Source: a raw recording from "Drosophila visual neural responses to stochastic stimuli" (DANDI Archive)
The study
The authors image neurons of the motion-detection circuit in the optic lobe of living fruit flies during visual stimulation, and alter ion channel expression in single cell types to ask how the timing of excitatory and inhibitory inputs bears on the speed tuning of motion detection. T4 cells, which detect moving light edges, receive excitation from Mi1 and Tm3 and inhibition from Mi4 and CT1.

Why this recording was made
It is one of many, not chosen for what it shows and possibly uneventful. This is a control female with no manipulation listed; other flies in the set carry RNAi against slowpoke or cacophony in Tm3. Two-photon imaging (930 nm) of Tm3 axons with GCaMP6f, brighter when calcium rises. One fluorescence panel. It is an excerpt (raw frames 6053-6832 of 11368), 4 raw frames averaged into each, about 0.31 s apart at the stated 13 Hz (the series header says 3 Hz, taken as an error), 0 to 59.69 s from clip start. Smoothing 1 px, fixed contrast, enlarged 2x; frames appear already motion-corrected, so jumps or black margins may remain. No bleaching correction was added. Scale and the stimulus during the clip are not stored; horizontal stripes or uniform flicker are probably stray stimulus light. Orientation may be rotated or mirrored.

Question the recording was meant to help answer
How does calcium in Tm3 axons change over time during visual stimulation in an unmanipulated fly, as a baseline for flies with altered channel expression?

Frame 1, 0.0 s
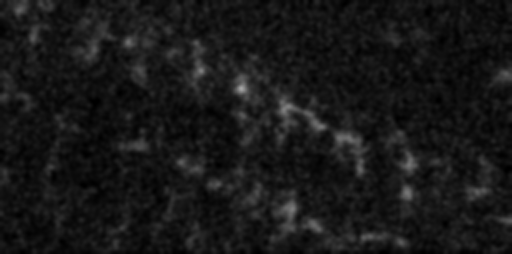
Tm3 neurons carry information about light increments through the medulla, and this fly's Tm3 axons are labelled with GCaMP6f. From other work, photoreceptors drive the lamina neuron L1, which releases glutamate when light dims. Brightening removes that inhibition, although GABA acting through Rdl receptors also contributes, so the ON response is not L1's alone (PMC6845231). Tm3 then depolarises, calcium enters its terminals through voltage-gated channels such as cacophony, and acetylcholine excites T4 dendrites in the deep medulla. Calcium-activated slowpoke potassium channels can help end the depolarisation. T4 compares this excitation with Mi1 excitation and Mi4 and CT1 inhibition, so the duration of Tm3's signal should matter for speed tuning. This unmanipulated fly provides the reference time course.

At this moment most of the labelled axons are dim, with moderately brighter swellings and thin connecting processes strung along a slanting band, and another scattered row below it. These are probably terminals and branches of neighbouring Tm3 cells, perhaps in different layers. Single cells cannot be separated, and in reconstructions Tm3 processes in the deep medulla do not line up one per column (PMC5435463). The brightest pieces, including the thin branched stretch mid-band, may hold more calcium, or simply more indicator or more axon in the focal plane. One frame cannot distinguish rest from a weak response, and the stimulus is unknown.

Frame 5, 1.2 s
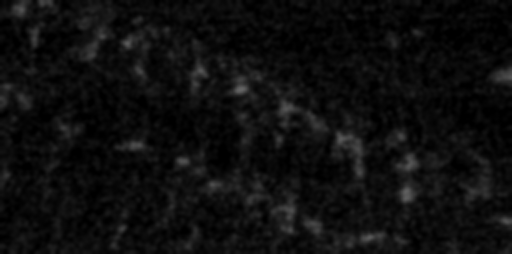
Some Tm3 axons are probably losing calcium here, most clearly in the middle of the band. The thin branched stretch and the bright swelling beside it dim in small steps over 1.2 s, while other pieces, such as the lower swelling near the far end of the band, change little. That unevenness suggests the mid-band axons began the clip at the tail of a response and are now returning toward rest, as pumps and exchangers clear calcium and GCaMP6f releases it. From other work, this indicator decays over several tenths of a second, so the drop would lag the real fall in calcium.

The evidence is weak. The unlabelled background also darkens, so less stray light could explain part of the dimming, and the branch blurs at 0.9 s, so a small focus shift could add to it. No terminal shows a clear calcium rise.

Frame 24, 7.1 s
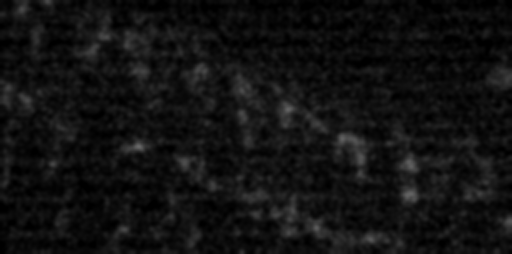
The Tm3 axons hold a low, roughly steady calcium level over these six seconds, with no terminal showing a lasting rise or fall. The hooked branch in mid-band and the paired swellings beyond it are about as bright at 7.1 s as at 1.2 s. Their changes in between reverse within about a second and come with blurring, most strongly at 2.5 s when the whole band smears, so brain movement through the focal plane explains them better than calcium does.

The mid-band dimming did not continue beyond about 2 s, which fits axons that had already reached baseline but equally fits the earlier drop having been focus or stray light.

The stray light changes character at about 2.2 s: faint stripes appear and persist to 7.1 s, and the background, uneven before, becomes steady. The display has therefore probably switched to a constant or blank state. That would give Tm3, which signals light increments, little to report, and it fits the quiet seen here; if the first second did contain a response, it fell before this switch.

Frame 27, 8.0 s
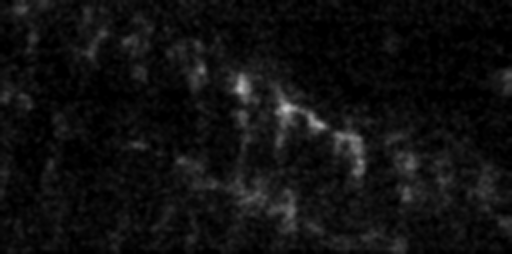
Tm3 axons in mid-band now give a fast, strong calcium response, the first clear one in this clip. The branch, the neighbouring swelling and the near end of the hook go from near baseline to clipped brightness within one 0.31 s step (7.4 s). The branch and swelling are still near clipping at 7.7 s, when the hook is already fading, and all are about halfway down or lower at 8.0 s. Lower-row terminals and the thin axons joining the rows light up too, so calcium probably rises at several depths of the same cells. The upper of the paired swellings beyond the hook roughly doubles as well, so the active group reaches a little past the hook, but terminals toward both ends of the band barely change, so neither stray light nor a simple focus shift explains this.

The rise falls in the very frame in which the stripes vanish and the background becomes unsteady, so a change on the display is the likely trigger. It probably brightened this part of the visual field, depolarising Tm3 and opening calcium channels, though its content is unknown. Repolarisation, perhaps aided by slowpoke, and calcium clearance would end the response; clipping prevents comparing decay rates.

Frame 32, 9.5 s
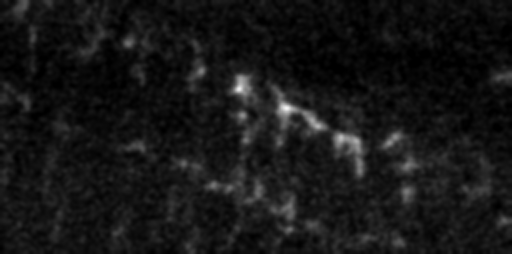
Mid-band Tm3 axons finish one calcium response and begin what looks like a second. The branch and its neighbouring swelling lose most of their remaining brightness by 8.3 s and stay dim through 9.2 s, so the signal falls from its clipped peak to near baseline in about a second. That is brief, though GCaMP6f's own decay is included and probably stretches the tail.

At 9.5 s the same branch, swelling and hooked branch brighten together within one step, along with a short piece just beyond the hook. Many terminals nearer the two ends change little, and lower-row terminals rise only modestly. The same group responding twice, about 2 s apart, suggests that these columns share a repeated local brightening and had recovered enough to be driven again; the stimulus is unknown.

This rise is weaker than the first, at least so far, and the axons also look sharper, so refocusing may contribute. One frame cannot show whether it has peaked.

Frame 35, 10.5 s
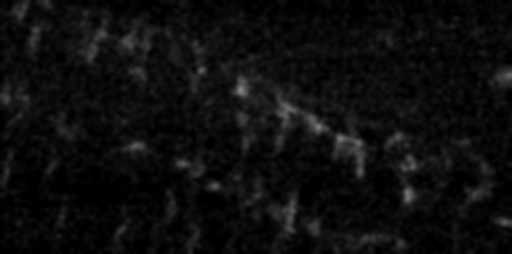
The second calcium response in the mid-band Tm3 axons is already ending, so it had peaked by about 9.5 to 9.8 s. The branch and its neighbouring swelling are brightest at 9.5 s and already lower at 9.8 s, while the hooked branch holds its level or rises slightly before fading at 10.2 s. By 10.5 s all three are dim, though still visible. Terminals toward both ends of the band do not share this fall, and some look slightly brighter, so local calcium clearance explains it better than reduced stray light, although the background also darkens and the focus shifts a little.

The response stayed weaker than the first and again lasted about a second, including GCaMP6f's own decay. Probably these columns received a smaller or briefer brightening, or had partly adapted. The hook's lag could mean light reached neighbouring columns in sequence, but a difference of one frame is too close to the noise to tell.

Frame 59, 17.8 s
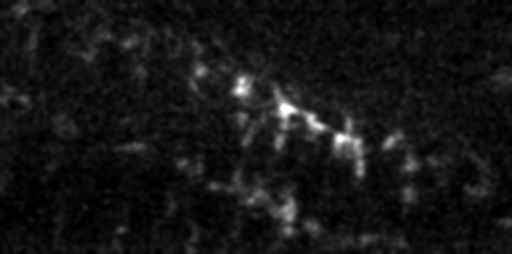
Mid-band Tm3 axons give a third strong calcium response after a long quiet stretch. Calcium finishes falling by about 11.4 s, so the 10.5 s level still held some of the second response's tail. The branch and hook then stay faint through 17.2 s without even a brief response. They begin to rise at 17.5 s, and by 17.8 s the branch, the swelling beside it and the hook are near or at clipping, with thin processes below them and lower-row terminals also raised. Terminals toward both ends stay level, which argues against stray light or a general focus change.

The quiet stretch coincides with a steady, striped background from 12.3 to 17.2 s, and the rise begins as the stripes vanish and the background turns unsteady. The first response began at the same kind of switch ten seconds earlier, so these axons are probably driven by the onset of a recurring display epoch, relayed through L1 and other lamina inputs. The strength of the response suggests Tm3 had recovered from whatever weakened the second one, whether adaptation or a weaker stimulus. Whether this one has peaked is unclear.

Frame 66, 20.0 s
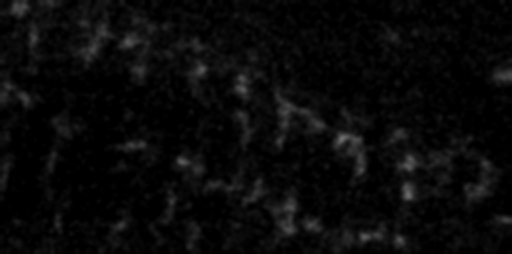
The third response peaks in the mid-band Tm3 axons at about 18.2 s and then ends. The branch, its neighbouring swelling and the hook stay high through 18.5 s, have dropped steeply by 19.1 s and are close to baseline from 19.4 s. High calcium thus lasted about three frames, against two in the first response. That hints at slightly more prolonged drive, probably longer local brightening, though a one-frame difference between clipped signals is a small margin. Lower-row terminals fade too, while the paired swellings beyond the hook hold or rise slightly, so calcium clearance explains the fall better than the darkening background.

The swelling before the branch already weakens by 18.5 s, when the short piece beyond the hook is about at its brightest. The hook also lagged in the second response, so excitation may pass sequentially across neighbouring axons, as a moving light feature would produce. Clipping and one-frame differences leave this tentative.

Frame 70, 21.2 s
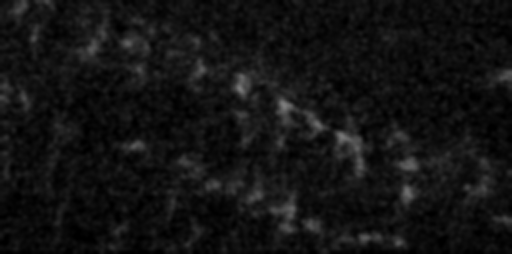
Mid-band Tm3 axons return to baseline after the third response and then give a weak local calcium rise. The branch and hook look hazier at 20.6 s as the focus shifts a little, and they regain their shape by 20.9 s. At 21.2 s the branch, the piece joining it to the hook and the hook's near end are brighter than at 20.0 s, the branch by about half once the lighter background is allowed for. The swelling and lower-row terminals rise slightly too, while the paired swellings beyond the hook and the terminals toward both ends stay level.

The rise stays local after background correction and the axons are no sharper than at 20.9 s, so refocusing or stray light alone does not explain it. It is probably a small response to a weak light increment in the part of the visual field these axons sample; the background is still unsteady, so the display was probably still changing. It is only a small fraction of the third response, which suggests a much weaker stimulus or some remaining adaptation.

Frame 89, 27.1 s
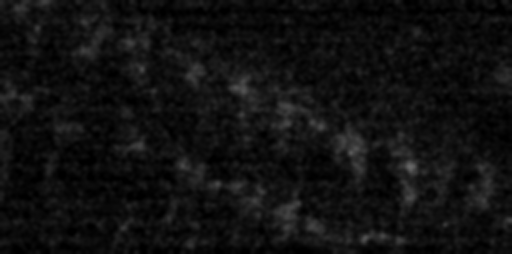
Mid-band Tm3 axons return to baseline and stay there for these six seconds. The weak rise at 21.2 s is fading at 21.5 s and gone by 21.8 to 22.2 s, while the paired swellings beyond the hook have regained their level by 22.2 s. When the branch is again well resolved at 26.2 s, it is still fainter than at 21.2 s, which supports a small, brief calcium rise there.

The fading near 24.3 s, and again at 27.1 s, comes with smearing along both rows, so tissue movement explains it better than calcium loss. Stripes return at 22.5 s with a steady background and last to 27.1 s. As in the two earlier striped stretches, no axon responds, even briefly, so this display state probably holds too little net brightening to drive Tm3.

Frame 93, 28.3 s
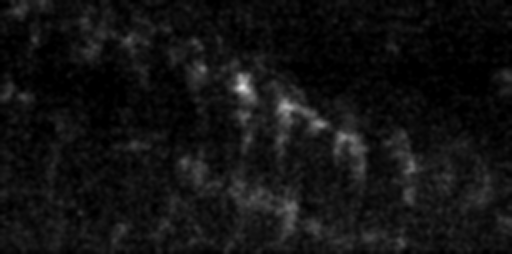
Mid-band Tm3 axons give a fourth strong calcium response, with onset within one step at 27.4 s and most of the decline over by 28.3 s. The branch, its neighbouring swelling, the near end of the hook and a lower-row terminal all rise steeply together, mostly to clipping. A terminal one step beyond the swelling also brightens and peaks at 27.7 s, while those nearer both ends of the band change little. Refocusing after the smear at 27.1 s adds to the step but cannot explain its size or local extent. The stripes vanish at 27.4 s, so this response, too, begins with a switch in the display.

The decline is uneven: the hook and lower-row terminals fade by 27.7 s, although that frame is blurred, the branch by 28.0 s, and the swelling stays near clipping until then. In the third response the swelling weakened first, so a fixed slowness of the hook axons looks less likely. The drive probably differed across the band, perhaps because the light pattern moved or was differently placed. The lower row falls no faster at first than the unclipped far limb of the hook, so its early fading need not mean faster calcium clearance at that depth.

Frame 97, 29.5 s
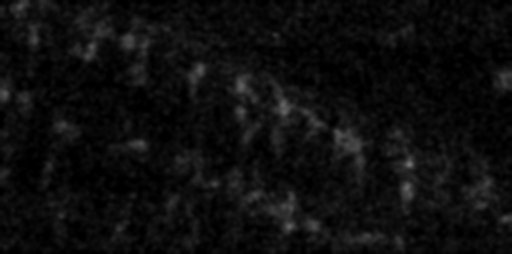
Some mid-band Tm3 axons give a brief fifth response just as the fourth ends. The swelling loses most of its remaining signal by 28.6 s, completing its decay. At 28.9 s the branch, the joining piece and the hook brighten together within one step, with the near end of the hook at clipping. They fall sharply by 29.2 s and are near baseline at 29.5 s. Sharper focus and a lighter background may inflate the rise, but the swelling's failure to brighten argues that local calcium entry drives much of it. Lower-row terminals rise only modestly.

The swelling had joined the earlier strong responses, so these axons do not always act as one unit; they probably sample different columns. Light may have reached only the branch and hook columns this time, or the swelling, active longest in the fourth response, may still have been adapted. The background also darkens by 29.5 s, but terminals toward the ends of the band hold up, so calcium clearance explains most of the local fall.

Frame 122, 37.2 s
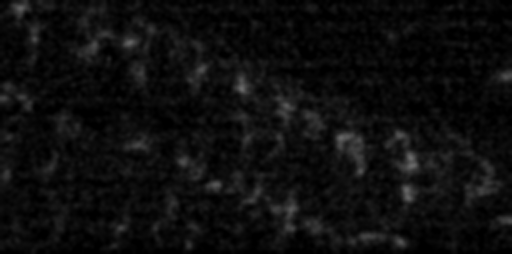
Mid-band Tm3 axons return to a low calcium level over these eight seconds, interrupted only by one weak response. The branch and hook stay dim but visible after the fifth response. At 31.4 s the branch, joining piece, near end of the hook and swelling brighten together for a single frame and fade by 31.7 s. The background is also lighter then, but after allowing for it the rise stays local, so a small calcium entry is likely. It is much weaker than the fifth response, so these columns probably met a smaller light increment or had partly adapted.

From 32.3 s stripes return, the background steadies, and no axon responds through 37.2 s, not even briefly. This quiet stretch repeats the earlier striped ones, so the axons respond only while the background is unsteady. The larger responses began near 7.4, 17.5 and 27.4 s, each as stripes vanished, which fits display epochs of about five seconds recurring every ten. Another is due about now, but none has begun by 37.2 s. Near 37.2 s the branch is fainter while the hook and paired swellings are crisper, which looks like a small shift through the focal plane.

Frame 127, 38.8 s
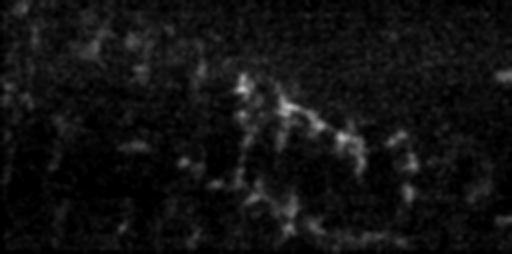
Mid-band Tm3 axons give a sixth strong calcium response, and this one builds gradually. The swelling, branch and near end of the hook brighten by 37.5 s, climb again at 37.8 s and reach clipping at 38.2 s, whereas the first and fourth responses jumped within one step. Calcium entry therefore probably outpaced clearance for over half a second, as prolonged or successive local brightening would cause. GCaMP6f's rise alone should not take that long.

The far limb of the hook catches up only at 38.2 s, so its column may have been driven later. Lower-row terminals and the thin processes leading toward them brighten too, while terminals toward both ends change little, again arguing against stray light.

Calcium drops clearly by 38.5 s, despite some blur, but the branch remains above its 37.2 s level at 38.8 s, so clearance is incomplete. Onset about ten seconds after the fourth response strengthens the idea of repeating stimulus epochs, though their content is unknown.

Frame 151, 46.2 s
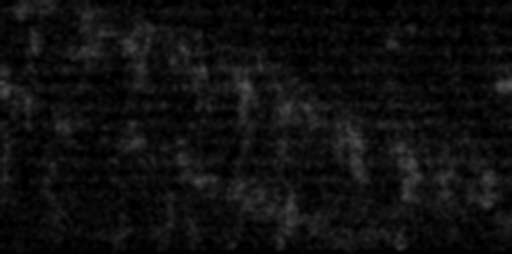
Mid-band Tm3 axons finish clearing calcium from the sixth response and then stay near baseline. The branch, the swelling before it and the near end of the hook dim clearly by 40.0 s. The branch and joining piece fade further by 40.3 to 41.5 s, while the paired swellings beyond the hook hold roughly steady, so the fall is mostly local calcium clearance rather than lost stray light.

The branch is still slightly raised at 40.0 s, almost two seconds after the peak, which is later than GCaMP6f decay alone should allow. The fall pauses near 39.4 s, most clearly in the joining piece and hook, but no separate peak like the second or fifth response follows. Some residual drive while the background is still unsteady probably slows the return.

Stripes and a steady background come back by 42.5 s, and these axons stay quiet throughout, as in earlier striped stretches. The dimming at 46.2 s smears both rows and the paired swellings alike, so tissue movement explains it better than a further calcium drop.

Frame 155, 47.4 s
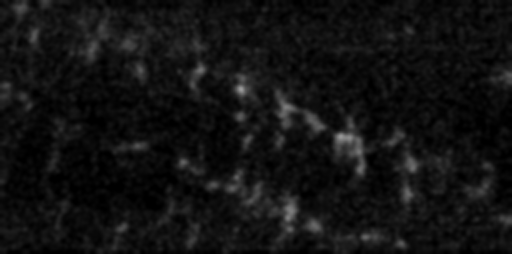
Mid-band Tm3 axons begin what looks like a seventh calcium response at 47.4 s, weaker so far than the earlier strong ones. The branch and hook regain their shape by 46.8 s as the tissue returns to focus, and stay dim at 47.1 s, which confirms that movement caused the fading at 46.2 s. Within the next step the swelling, branch, joining piece and near end of the hook brighten together, as do several lower-row terminals, but none is clearly clipped. Because these axons were already resolved, refocusing explains little of this step. The paired swellings beyond the hook stay level or dim slightly, so the somewhat lighter background cannot explain it either.

Calcium entry is therefore the likely cause, probably driven by local brightening. The onset again falls about ten seconds after the previous strong response, as predicted if stimulus epochs repeat. Whether the rise will build gradually, as the sixth did, or has already peaked is not yet clear.

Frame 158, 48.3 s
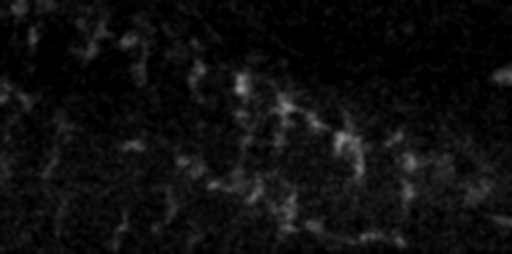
The seventh calcium response in the mid-band Tm3 axons becomes a strong one, peaking at about 47.7 s and mostly over by 48.3 s. The modest brightening at 47.4 s was therefore its foot, perhaps because calcium entry began late in that averaged frame, the first one without stripes. At 47.7 s the swelling, branch, joining piece and near end of the hook clip, and lower-row terminals and the terminal just before the swelling also rise. The paired swellings beyond the hook change little, so the drive was local.

The branch and joining piece drop first, by 48.0 s, while the swelling and near end of the hook stay near clipping until then. In the fourth response the hook fell before the branch. This changing order argues against fixed differences in clearance between these axons and points to differing input across the band, though clipping hides true peaks. By 48.3 s most of the signal is gone, but the swelling and hook are still about half again as bright as before the response, despite a darker background, so their calcium has not fully cleared.

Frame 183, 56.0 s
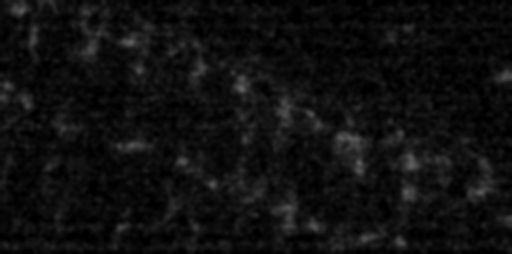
Mid-band Tm3 axons give an eighth, weaker calcium response before the seventh has fully cleared, then return to baseline. The branch, joining piece, swelling and near end of the hook brighten at 48.6 s and stay raised through 49.5 s, while the paired swellings beyond change little, so renewed local calcium entry is the likely cause. The hook is brightest at 48.6 s and the swelling at 49.2 s, so the drive probably shifted along the band. The signal falls by 49.8 s, rises slightly once more at 50.5 s and is low by 51.7 s; blurring exaggerates the dimness at 52.3 to 52.6 s. The swelling takes part this time, so its absence from the fifth response was not a fixed property.

Stripes and a steady background last from 52.3 to 56.0 s, again without any response. The stronger follow-ups came about 2.1, 1.5 and 0.9 s after the starts or peaks near 7.4, 27.4 and 47.7 s. Those after 18.2 and 38.2 s were weak or absent. The first rise of each epoch is thus regular while later ones are not, as expected if an irregular light sequence follows each onset. If the ten-second cycle continues, the next epoch should begin near 57.5 s.

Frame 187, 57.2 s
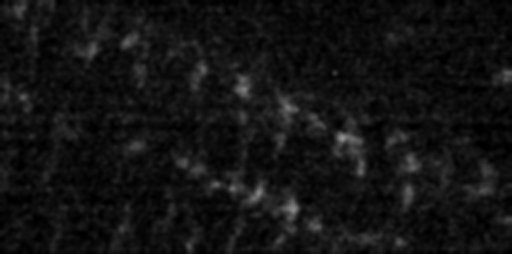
Mid-band Tm3 axons are probably starting a ninth calcium response at 57.2 s, after staying near baseline for most of this interval. The near end of the hook, the branch, the swelling and two lower-row terminals brighten together in the last step. The paired swellings beyond the hook stay level, and an elongated lower-row terminal further back along the row is dimmer than at 56.0 s, so a general increase in stray light does not fit. The lower-row terminals rise about as clearly as the band, which suggests calcium entry at both depths.

The rise is small and unclipped, and the hook was hazier at 56.9 s, so a focus change could explain part of it, but the field as a whole is no sharper. The timing favours a real onset: it comes about ten seconds after the seventh response began, and the stripes are weakening as if the display were about to switch. This frame probably averages the end of the steady state with the very start of the response. A climb in the next frames would support that; a return to baseline would point to focus.

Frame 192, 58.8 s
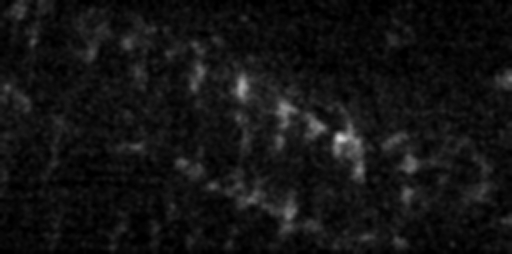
Mid-band Tm3 axons give the predicted ninth response, strong and sustained, peaking between 57.8 and 58.2 s. The swelling, branch, joining piece and near end of the hook brighten steeply by 57.5 s, mostly to clipping, and the hook's far limb catches up at 57.8 s. The terminal before the swelling and the lower-row terminals rise as well, while the paired swellings beyond the hook barely change, so the modest step at 57.2 s was probably a true foot.

High calcium lasts through 58.2 s, at least 0.7 s as in the third response, which suggests prolonged local drive. At 58.5 s the swelling and branch have fallen together, while the hook's near end stays brightest. The hook's longer signal could mean later or longer light there, though clipping and blur limit the comparison. By 58.8 s most calcium has cleared, leaving some signal in the hook.

The stripes vanish at 57.5 s, so all six strong responses in the clip began at this same display switch, about ten seconds apart. The onset here is mostly abrupt, unlike the sixth's climb, so onset speed varies even though the switch recurs regularly.

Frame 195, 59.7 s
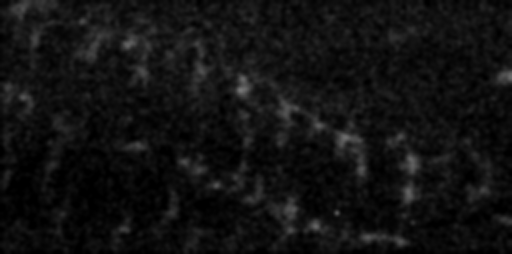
Mid-band Tm3 axons clear the rest of the ninth response's calcium and end the clip near baseline. The near end of the hook loses its bright spot by 59.1 s, and the branch and joining piece fade in smaller steps through 59.7 s. The paired swellings beyond the hook hold or briefly brighten, and a thin lower-row process becomes crisper, so a general loss of light does not explain the decline. That sharpening does suggest a small focus shift, which may add to the last local dimming.

The tail lasts about 1.5 s after calcium was last high, so pumps and exchangers, GCaMP6f's own decay and perhaps some residual drive probably all contribute. No second peak has appeared in the two seconds since onset, but the background is still unsteady and the display epoch unfinished, so a later one cannot be excluded. For this control fly, the baseline is thus brief, local calcium rises at the start of each display epoch, irregular weaker ones within it, and nearly full recovery before the next; clipping and the unknown stimulus prevent reading true amplitude or kinetics from these frames.

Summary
Tm3 axons carry brightness increments to T4 dendrites. From other work, brightening relieves L1's glutamatergic inhibition, with GABAergic inhibition also contributing (PMC6845231), so Tm3 depolarises, calcium channels open and acetylcholine is released. Potassium currents, pumps and exchangers then restore rest, and GCaMP6f reports the calcium with a lag.

Here most axons stayed near a low calcium level, while a mid-band group and some lower-row terminals responded repeatedly. Strong rises began near 7.4, 17.5, 27.4, 37.5, 47.4 and 57.2 to 57.5 s. Weaker or more partial ones followed at 9.5, 28.9 and 48.6 to 49.5 s, with very small ones at 21.2, 31.4 and 50.5 s. Signals usually fell most of the way within about a second, though tails after 38.2 and 57.8 s lasted longer. The axons were near baseline again by 59.7 s. The upper of the paired swellings beyond the hook joined clearly only in the first and sixth responses, and terminals toward both ends of the band never did, so the drive was local. Shared fadings, as near 2.5, 24.3, 46.2 and 52.6 s, came with blurring and were probably tissue movement.

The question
The movie answers partly. In this control fly, Tm3 calcium rises briefly and locally, sometimes within one 0.31 s step (7.4, 27.4 s), sometimes over two or three (37.5 to 38.2 s), and recovers almost fully. High calcium lasted at least 0.7 s near 18.2 and 57.8 s. At 28.3 s the swelling still holds signal while the hook has faded further; at 47.4 s a response is starting; at 59.7 s calcium is low. True amplitudes and decay constants cannot be read, because peaks clip, frames are averaged, focus shifts and the stimulus content is unknown. Without a matched comparison with RNAi flies, no channel effect can be judged.

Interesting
First, stray light marks a ten-second cycle. Stripes with a steady background fill about 2.2 to 7.1, 12.3 to 17.2, 22.5 to 27.1, 32.3 to 37.2, 42.5 to 47.1 and 52.3 to 57.2 s; between them the background is unsteady. Every strong response begins as the stripes vanish, and apart from the foot at 57.2 s none occurs while they are present. Tm3 is therefore probably driven by the start of a changing stimulus and rests during a constant one. Confidence in the timing is high, in the display's content low. Aligning the full recording to the stimulus log would test this.

Second, later responses within an epoch vary: about 2.1, 1.5 and 0.9 s after three of the first rises or peaks, weak or absent after others. An irregular light sequence or adaptation could explain this. Larger follow-ups fell in alternate epochs, but three cases are too few to show a 20 s alternation. Repeating one fixed sequence would separate stimulus from adaptation.

Third, neighbouring axons differ in timing and participation: the swelling outlasted the hook near 28 s, missed the 28.9 s response and weakened before the hook near 18.5 and 58.5 s. They probably sample different parts of the visual field. Confidence is moderate; receptive-field mapping and opposite motion directions would test it. Lower-row terminals rise with the band, and no reliable difference in decay between the rows remains once clipping is considered; faster, unsaturated imaging of both depths in single Tm3 cells would be needed to find one.

